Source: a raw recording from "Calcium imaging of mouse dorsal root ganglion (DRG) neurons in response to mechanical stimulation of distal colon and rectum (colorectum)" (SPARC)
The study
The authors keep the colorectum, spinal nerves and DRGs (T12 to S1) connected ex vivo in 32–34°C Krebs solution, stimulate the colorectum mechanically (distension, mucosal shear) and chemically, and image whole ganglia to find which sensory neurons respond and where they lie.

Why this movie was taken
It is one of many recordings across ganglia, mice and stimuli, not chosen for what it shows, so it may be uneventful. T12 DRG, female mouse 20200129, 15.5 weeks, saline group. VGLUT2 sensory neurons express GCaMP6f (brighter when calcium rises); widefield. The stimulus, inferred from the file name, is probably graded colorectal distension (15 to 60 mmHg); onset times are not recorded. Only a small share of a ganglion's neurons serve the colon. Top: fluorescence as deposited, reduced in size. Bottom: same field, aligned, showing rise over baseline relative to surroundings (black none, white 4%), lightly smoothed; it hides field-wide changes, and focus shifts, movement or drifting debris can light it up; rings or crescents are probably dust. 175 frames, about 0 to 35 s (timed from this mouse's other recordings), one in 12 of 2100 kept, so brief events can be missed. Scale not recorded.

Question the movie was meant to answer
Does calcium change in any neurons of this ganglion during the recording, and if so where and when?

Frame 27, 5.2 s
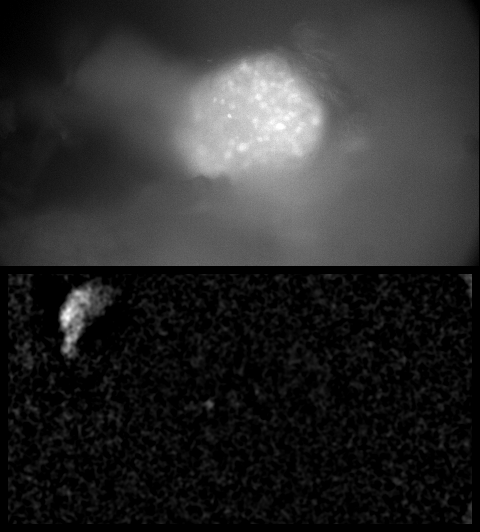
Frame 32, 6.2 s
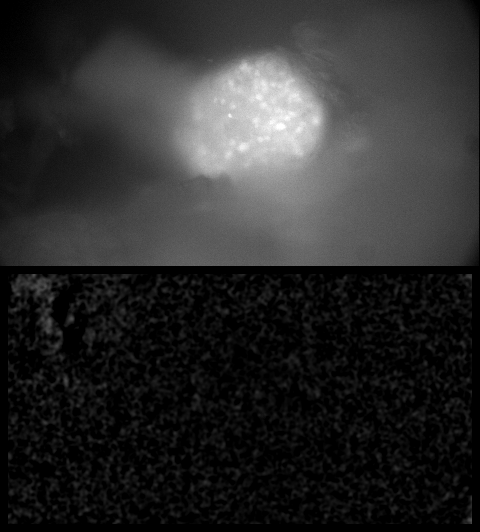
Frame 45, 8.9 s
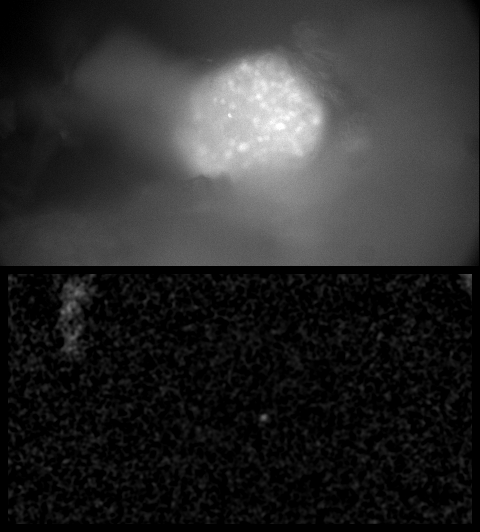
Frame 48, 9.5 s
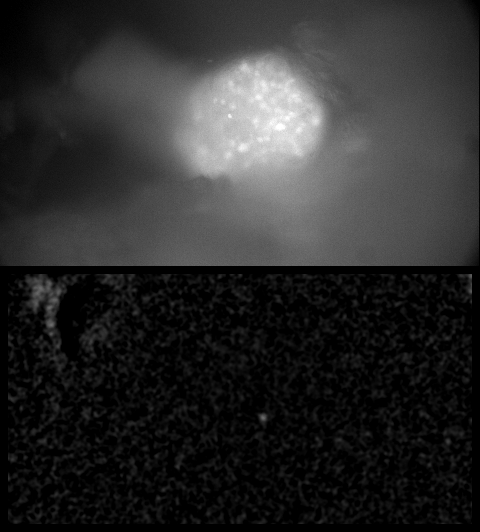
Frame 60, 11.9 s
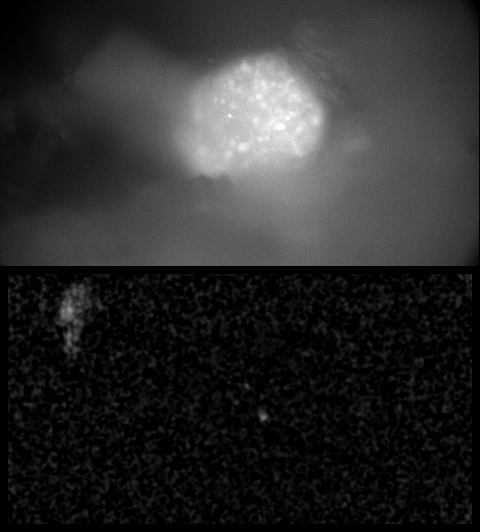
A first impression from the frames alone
One sensory neuron loads with calcium over seconds, holds a plateau of about 11 s, declines over about 9 s and climbs again. Seen: this soma starts to rise near 3.6 s, reaches almost 5% above its starting level by about 9 s, stays there until about 20 s, falls to about 2% near 29 s and is back near 4% by 32 to 35 s. Neighbouring somata stay flat, and the cell ignores many reversals of the moving tissue by the nerve. Established: a single spike gives a faster GCaMP6f rise and a decay of about a second. Inference: repeated spiking that waxes and wanes fits best, with slow store or mitochondrial release as an alternative. If the protocol ran four 5 s distension steps back to back, a low-threshold, slowly adapting afferent that saturates early could stay raised for about 20 s, which roughly matches. The second climb would then need a new stimulus or an intrinsic rhythm. The summary reports slow swelling at the same place during mucosal shear, which suggests either sensitivity to both stimuli or a rhythm independent of stimulus.

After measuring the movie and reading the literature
Slow calcium plateau in one cell, cause untested
In a living mouse sensory ganglion, one small cell-sized spot slowly gained calcium, stayed raised for over ten seconds, faded and rose again; it began about three seconds before the first tissue movement that may mark the gut stimulus, which hints at ongoing activity but does not prove it.

What cannot be settled comes first. There is no pressure log, stimulus-free movie, nerve block or full-rate trace, so neither the stimulus link nor the mechanism was tested.

The signal itself is real. One cell-sized spot is flat until 3.0 s, climbs to +5.7% by about 9 s, falls after about 20-22 s to +2.6% near 28-29 s, and climbs again to +4.5%. None of 300 control spots exceeded 0.71%. Its position and width stay stable, and it follows neither ganglion movement nor sharpness. Two details differ from the first account: the spot is not brighter than its surround at rest, and a smaller spot 36 px away rises within 0.15 s of it.

Did distension cause it? The ganglion first moves near 6.1 s in 4 of 6 movies, one other is shifted to 9.9 s and one shows no clear step. If that movement marks the stimulus, which is inference, the cell started about three seconds early and had gained 3%, beyond all 268 controls. Across five movies, 23 onsets ignore the movement steps (3 within 1.5 s after one, 3.4 expected), but without a known responder this null is weak.

Several measurements point the other way. The cell's second rise phase starts 1.0 s after a step and its third 0.8-1.0 s before one. In the shear movie its onset nearly coincides with the step. Two other cells start 0.7-1.6 s before a step, so movement may lag the stimulus. The shift signal before 6 s is contaminated by two-state flips, which I attribute to alignment rounding. A gentle first pressure step that moved nothing remains possible. Ongoing activity is favoured at about even odds, not shown.

Could data handling produce it? Keeping 1 frame in 12 can hide ripple faster than about 2.5 Hz, but a twenty-second change repeated at the same spot in another recording is unlikely to be aliasing. Widefield overlap could merge two cells; the stable centre argues against this without excluding it. The processed panel was not used for the traces.

Firing too fast to resolve and spike-free calcium release look alike here. The source paper does not describe this cell. Its criterion of 3% within 200 ms would miss this rise, at most 0.54% per 0.2 s in this sampling. Spontaneous DRG calcium activity is already published (PMC11017743), so this is one more case, in one cell, of a known kind.

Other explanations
1. Slowly adapting colonic afferent driven by distension, about 27%. For: raised time roughly matches four steps; a second rise phase 1.0 s after the first step; active at the start of shear. Against: first rise 3.1 s before the first movement, no clear staircase. A gentle first pressure step that does not move the ganglion would rescue it. 2. An unlogged event near 2.9 s, about 13%. For: B starts within 0.15 s of A. Against: the courses then differ and controls do not move. 3. Spike-free store or mitochondrial release, or an injured cell, about 5% as a separate cause; not separable here. 4. Satellite glia, about 3%. For: glial signals at arbitrary intervals are published. Against: VGLUT2-Cre targets neurons; filled disc, not ring. 5. Focus, motion, debris or registration, about 2%. Against: stable footprint, flat controls, same spot in a second recording.

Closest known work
Nearest: PMC11017743 (opened, passages): spontaneous calcium activity in DRG neurons in vivo with GCaMP6s, tested with lidocaine. Same kind of phenomenon; differs in L4, inflamed paw, slower indicator and a nerve-block test that is missing here. PMC7991386 (opened): same preparation, indicator and stimuli; summed rises during firing, no slow activity before stimulus. PMC6513768 (opened, passages): same group, lumbosacral, 5 s steps; transients sum above 0.5 Hz and are resolved up to 4 Hz. PMC11024818 (opened, passages): satellite glial signals unlinked to neuronal firing. PMC12140901 (opened, passages): clustered firing of adjacent DRG neurons after nerve injury, relevant to A and B, but injured animals. PMC10564127 (abstract only): glial transients in zebrafish. Left as new: only that one such plateau is seen in a colon-attached thoracolumbar ganglion.

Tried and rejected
Shift, sharpness and left-tissue brightness do not explain the trace. No single-spike ripple: plateau residual 0.36% against control 5-95% range 0.25-0.38%, while three fast positions give 0.60-0.75%. Onset census against movement steps: no clustering after, before or around steps (3, 4 and 5 of 23; p=0.69, 0.47, 0.51). Movement at 1.8 s in the main movie: rejected as a two-state flip shared by all quadrants. Bleaching: ganglion falls about 1%, wrong sign. Spot C (238,137) fluctuates negatively, not pursued. First registration failed on a library argument and was rerun. Two step fits (26.15 s main, 23.74 s lyr3_2) had no usable error and were dropped.

